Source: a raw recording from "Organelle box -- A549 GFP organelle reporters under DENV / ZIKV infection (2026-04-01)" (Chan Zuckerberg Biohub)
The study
Live human A549 lung adenocarcinoma cells, each well carrying one GFP-tagged organelle marker, were filmed in 3D on a spinning-disk confocal, uninfected or after adding Dengue or Zika virus. With this marker there are 16 uninfected fields (wells C1, C2), 17 Dengue and 17 Zika.

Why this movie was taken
It is one uninfected control field (well C1) of a systematic collection for comparing organelles and cell state with and without virus; nobody chose it for what it shows. Left panel: GFP-tagged EEA1, marking early endosomes, as a maximum projection that may miss part of the cells' depth, shown with gamma 0.7; the brightest parts may saturate. Right panel: label-free phase of the same field, a single plane, so the panels differ in depth coverage. There is no nuclear, membrane or infection marker. Scale 0.352 µm per pixel, about 210 µm across each panel. Only 4 frames, at 0, 6, 12 and 18 h after the first; cells can move, divide or detach unseen between them. Bleaching, drift and focus are uncorrected. Fields of one well may overlap.

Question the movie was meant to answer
In cells given no virus, what do the EEA1 signal and the cells' shape, number and arrangement look like over 18 h, and does anything change?

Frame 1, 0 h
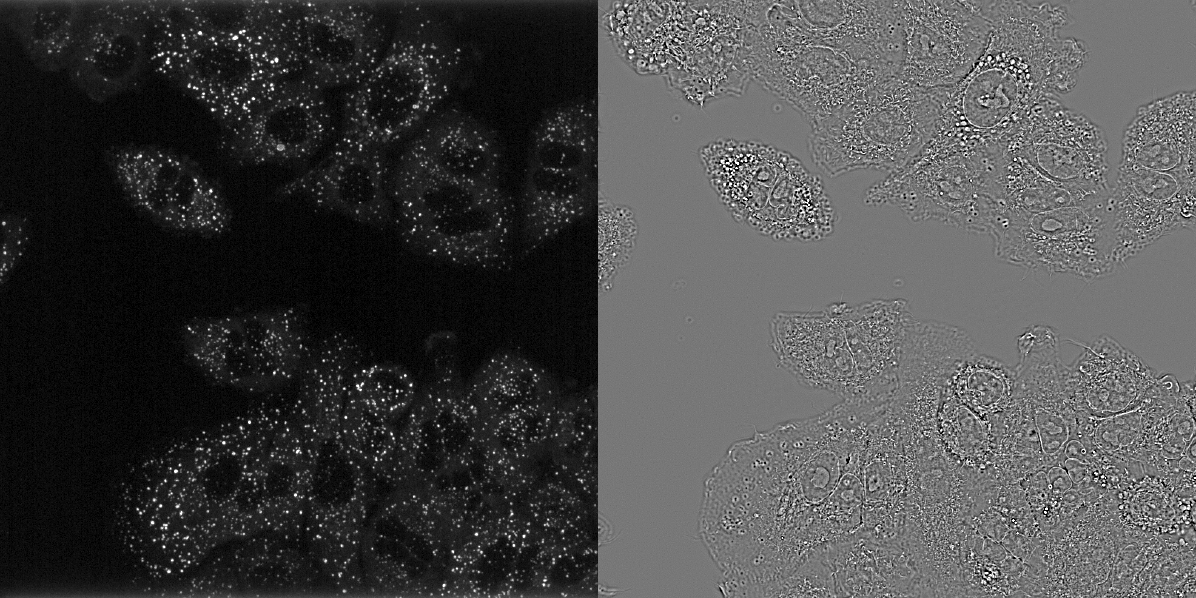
These A549 cells, an epithelial line from a lung adenocarcinoma, continually take up membrane and cargo, and EEA1 marks the first sorting station for that traffic. EEA1 is a long coiled-coil tether that binds Rab5-GTP and the lipid PI3P on early endosomes, drawing vesicles together to fuse; cargo is then recycled or sent on toward lysosomes. Dengue and Zika enter by endocytosis and fuse from within acidic endosomes, so this uninfected field shows how the compartment and the cells behave over 18 h without virus.

At the start the cells look well spread and adherent, forming two cohesive islands with open substrate between them, into which the islands could expand. A lens-shaped unit with two nuclei sits alone in the gap, either a binucleate cell or two closely apposed cells, possibly recent sisters. EEA1 sits on many separate puncta throughout the cytoplasm, over a faint haze that is probably the cytosolic pool, while nuclei are largely excluded. Puncta number and brightness differ between neighbours, probably from unequal tagged-protein levels or endocytic activity. One cell in the upper island carries an unusually large EEA1 body beside its nucleus, perhaps an enlarged or clustered endosome. I see no clear mitotic or dying cell.

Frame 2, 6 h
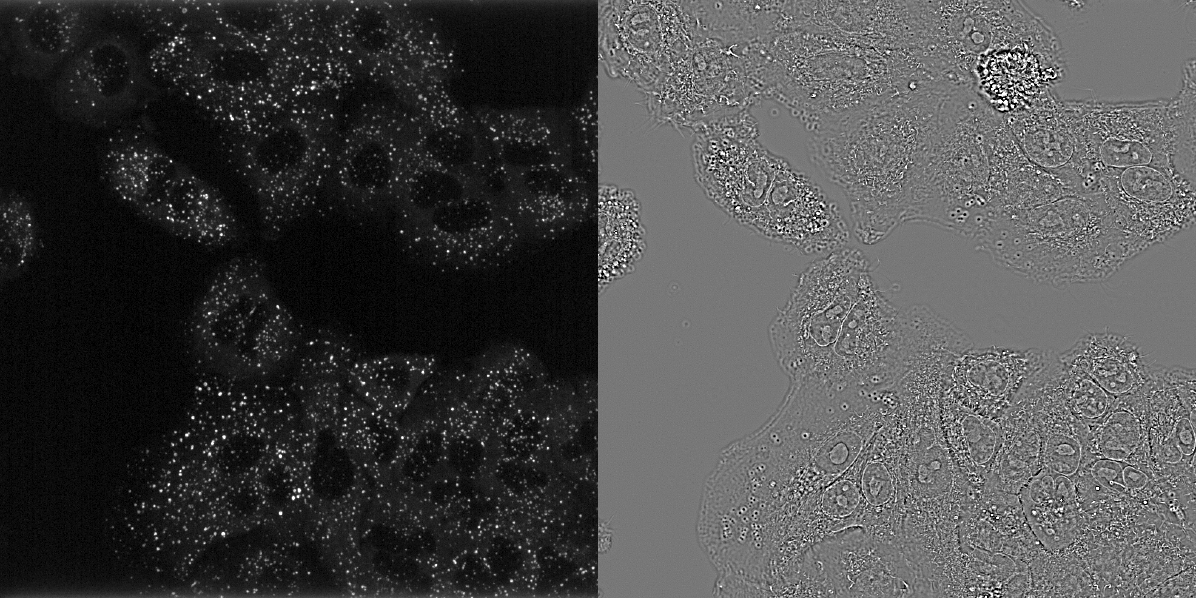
The two islands are drawing together as their edge cells migrate and spread into open substrate, probably by actin-driven lamellipodia. The paired-nucleus cell or cells at the tip of the lower island have reoriented toward the gap, and the formerly isolated lens-shaped unit has lengthened. Its two nuclei remain side by side, so it could still be binucleate or two cells. Both now lie almost against an advancing margin of the upper island.

In the upper island, a rounded, highly refractile, blebbed body now sits where a granule-ringed cell lay at 0 h. That cell probably died and was lifted from the sheet. A mitotic cell would be smoother, and little EEA1 marks this body, though the projection may miss its top.

Elsewhere EEA1 remains on scattered puncta, consistent with ongoing vesicle fusion and turnover. The large EEA1 body beside a nucleus is no longer evident, suggesting that it was transient or moved.

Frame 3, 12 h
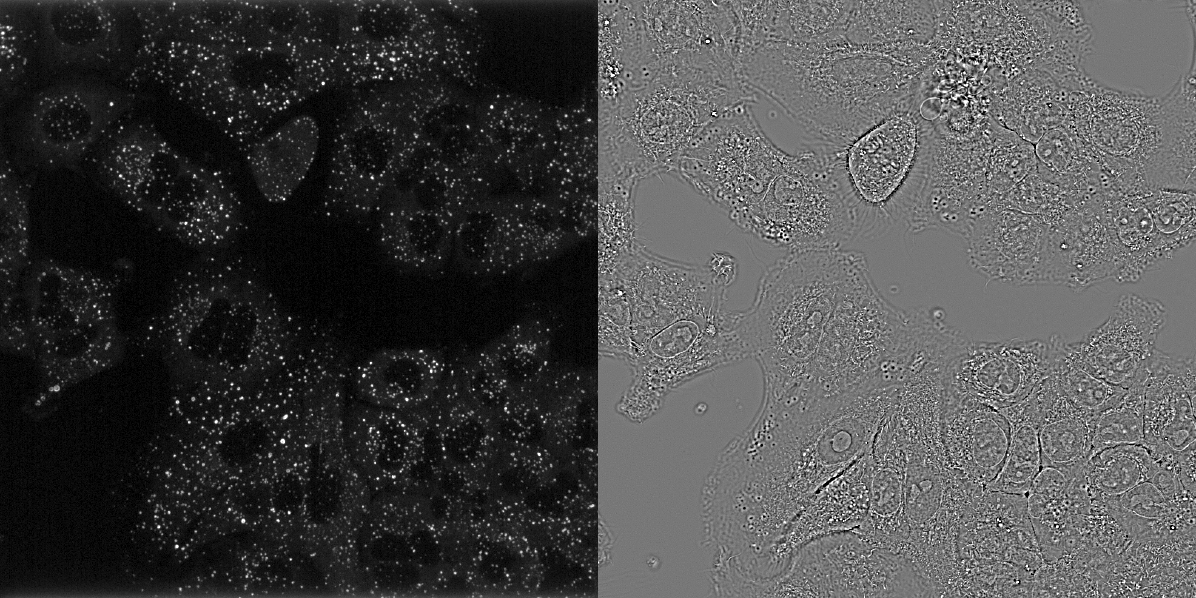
A cell in the upper island has probably entered mitosis. Where a broad, flat cell with a clear nucleus lay at 6 h, a compact, smooth-edged cell now stands with fine retraction fibres still anchored around it. EEA1 haze fills this cell with no dark nuclear region, as expected if the nuclear envelope has broken down, and its puncta are dispersed and somewhat dimmer than most in the field. The haze is no brighter than the cytoplasm beside this cell's nucleus at 6 h, so it need not mean that EEA1 has left endosomes. In other human cells Rab5 endosomes gather at the spindle poles before nuclear envelope breakdown and then disperse [PMC6163544]. No chromosome plate is clear here, so a detaching cell is not excluded.

Spread cells continue to close the gap, and cells now cover about 85% of the field, up from about 73%. The paired-nucleus unit at the lower island's tip has flattened and now meets the lens-shaped unit, while cells entering beside it have advanced to touch it. One of these has a narrow extension carrying a row of enlarged EEA1 bodies, some ring-like and up to about 2 µm across, probably swollen or clustered endosomes.

The presumed corpse is less compact and refractile, with vesicles beside it, probably breaking down or being engulfed. Elsewhere the punctate EEA1 pattern persists.

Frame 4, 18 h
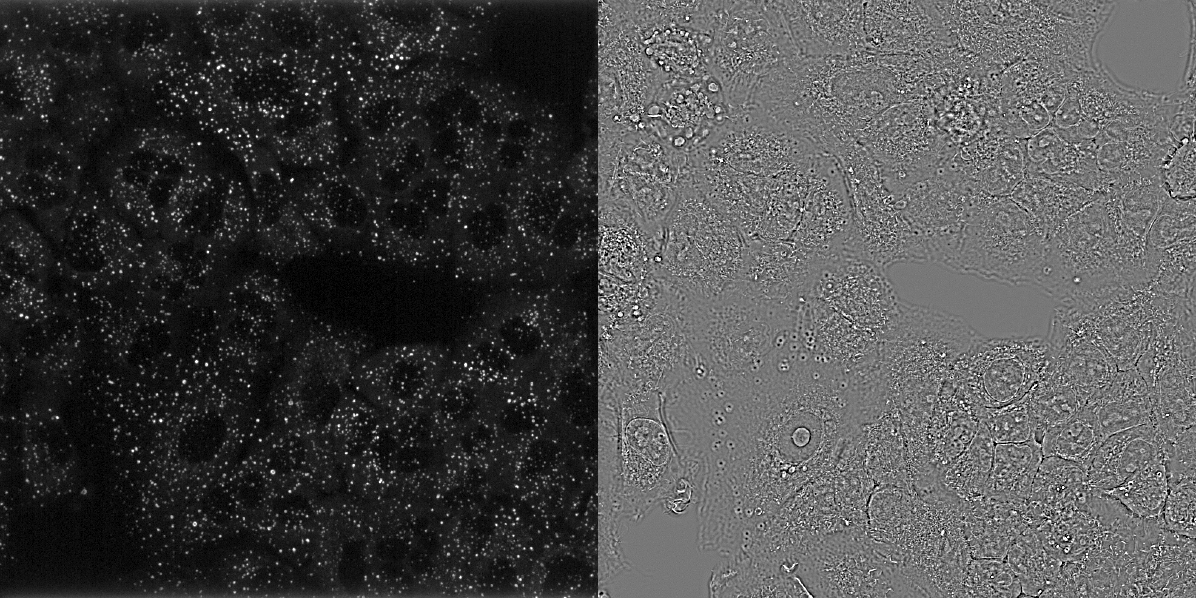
The two islands have joined into a nearly continuous sheet. Migrating and spreading cells have filled most of the substrate between them, covering about 95% of the field and leaving a smooth-edged hole bordered by thin lamellae and two other open patches at the field's margin. Incoming cells and some division probably both contributed, but six-hour gaps prevent most lineages, including the two paired-nucleus units, from being followed securely.

The compact, haze-filled cell is gone. Spread cells with dark nuclei and separate EEA1 puncta occupy its place, consistent with mitotic exit, though I cannot identify a clear daughter pair. Another compact, refractile-edged cell filled with EEA1 haze now stands at the margin of the field, perhaps rounding for division or detaching.

The presumed corpse is now a lower granular residue, supporting breakdown or clearance by neighbours. In the upper island, two adjacent bodies ringed by refractile blebs or vesicles now lie close to where two spread, dimly labelled cells lay at 12 h. They are probably dying cells, so some loss may occur without virus, though debris or cells blebbing after division are not excluded.

The row of enlarged EEA1 bodies is no longer evident. Throughout the sheet EEA1 remains punctate, at about 90 puncta per 1000 µm² of cell cover compared with about 80 at 12 h, without a field-wide shift to enlarged or perinuclear clusters, so early endosomes appear maintained as the cells crowd together.

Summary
A549 cells sort internalised cargo in early endosomes, where EEA1, recruited by Rab5-GTP and PI3P, tethers vesicles before they fuse. At 0 h two cohesive islands carried many separate EEA1 puncta, with nuclei largely excluded and marked differences between neighbours. By 6 h edge cells had spread into open substrate, narrowing the gap, and a granule-ringed cell's place held a blebbed, refractile body, probably that cell dying. At 12 h further spreading and incoming cells had linked the islands. One compact cell with retraction fibres, EEA1 haze and no visible nuclear exclusion was probably in mitosis. By 18 h a nearly continuous sheet surrounded a small hole, the compact cell was gone, and the presumed corpse had become a low residue. Two bleb-ringed bodies suggested further death, and another compact cell stood at the field's margin. EEA1 stayed punctate throughout. Endosomes probably kept fusing and turning over, although four still images show a maintained pattern rather than the traffic itself.

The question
The movie answers partly. Without virus, most cells keep scattered EEA1 puncta in all four frames, at about 80 to 90 per 1000 µm² of cell cover, with no field-wide enlargement or perinuclear clustering. Cell arrangement changes clearly: cells cover about 68, 73, 85 and 95% of the field at 0, 6, 12 and 18 h as the two islands approach, link and merge. Cell numbers in view appear to rise, but immigration and division cannot be separated. Individual changes also occur: probable deaths at 6 and 18 h, a probable mitosis at 12 h, and large or ring-like EEA1 structures seen only at 0 and 12 h. Three other uninfected fields, one from the same well and two from another, also filled in, from 62-78% to 84-96% cover, with about 70 to 100 puncta per 1000 µm², and they too contain rounded cells and probable corpses. Small changes in brightness or puncta number are uninterpretable without correction for bleaching and focus, and a few fields cannot define the control range.

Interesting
The compact cell at 12 h looks diffuse mainly because no nucleus excludes the haze, which is no brighter than its cytoplasm beside the nucleus at 6 h. Its puncta are somewhat dimmer than the field's, but rounded cells with visible chromosome plates in another uninfected field do not share this consistently. Confidence is moderate that it is mitotic, low for EEA1 release. Minute-scale imaging with a DNA marker and a cytosolic volume control would test this.

The probable death at 6 h arose where a cell ringed by refractile granules lay at 0 h. The granules could be lipid droplets or vacuoles marking stress beforehand. However, two granule-ringed neighbours in the lower island stayed attached with clear nuclei, so granules alone do not predict death. Lipid and lysosome dyes with a caspase reporter, followed across many cells, would test any link.

A very broad, vesicle-bearing cell in the lower island shows a single prominent nucleolus-like body about 7 µm across in all four frames, irregular at 0 h and nearly circular by 18 h. It could reflect nucleolar fusion, altered nucleolar activity, polyploidy or a senescence-like state; confidence in any of these is low. Fibrillarin and DNA-content staining, EdU and senescence-associated β-galactosidase would distinguish them.

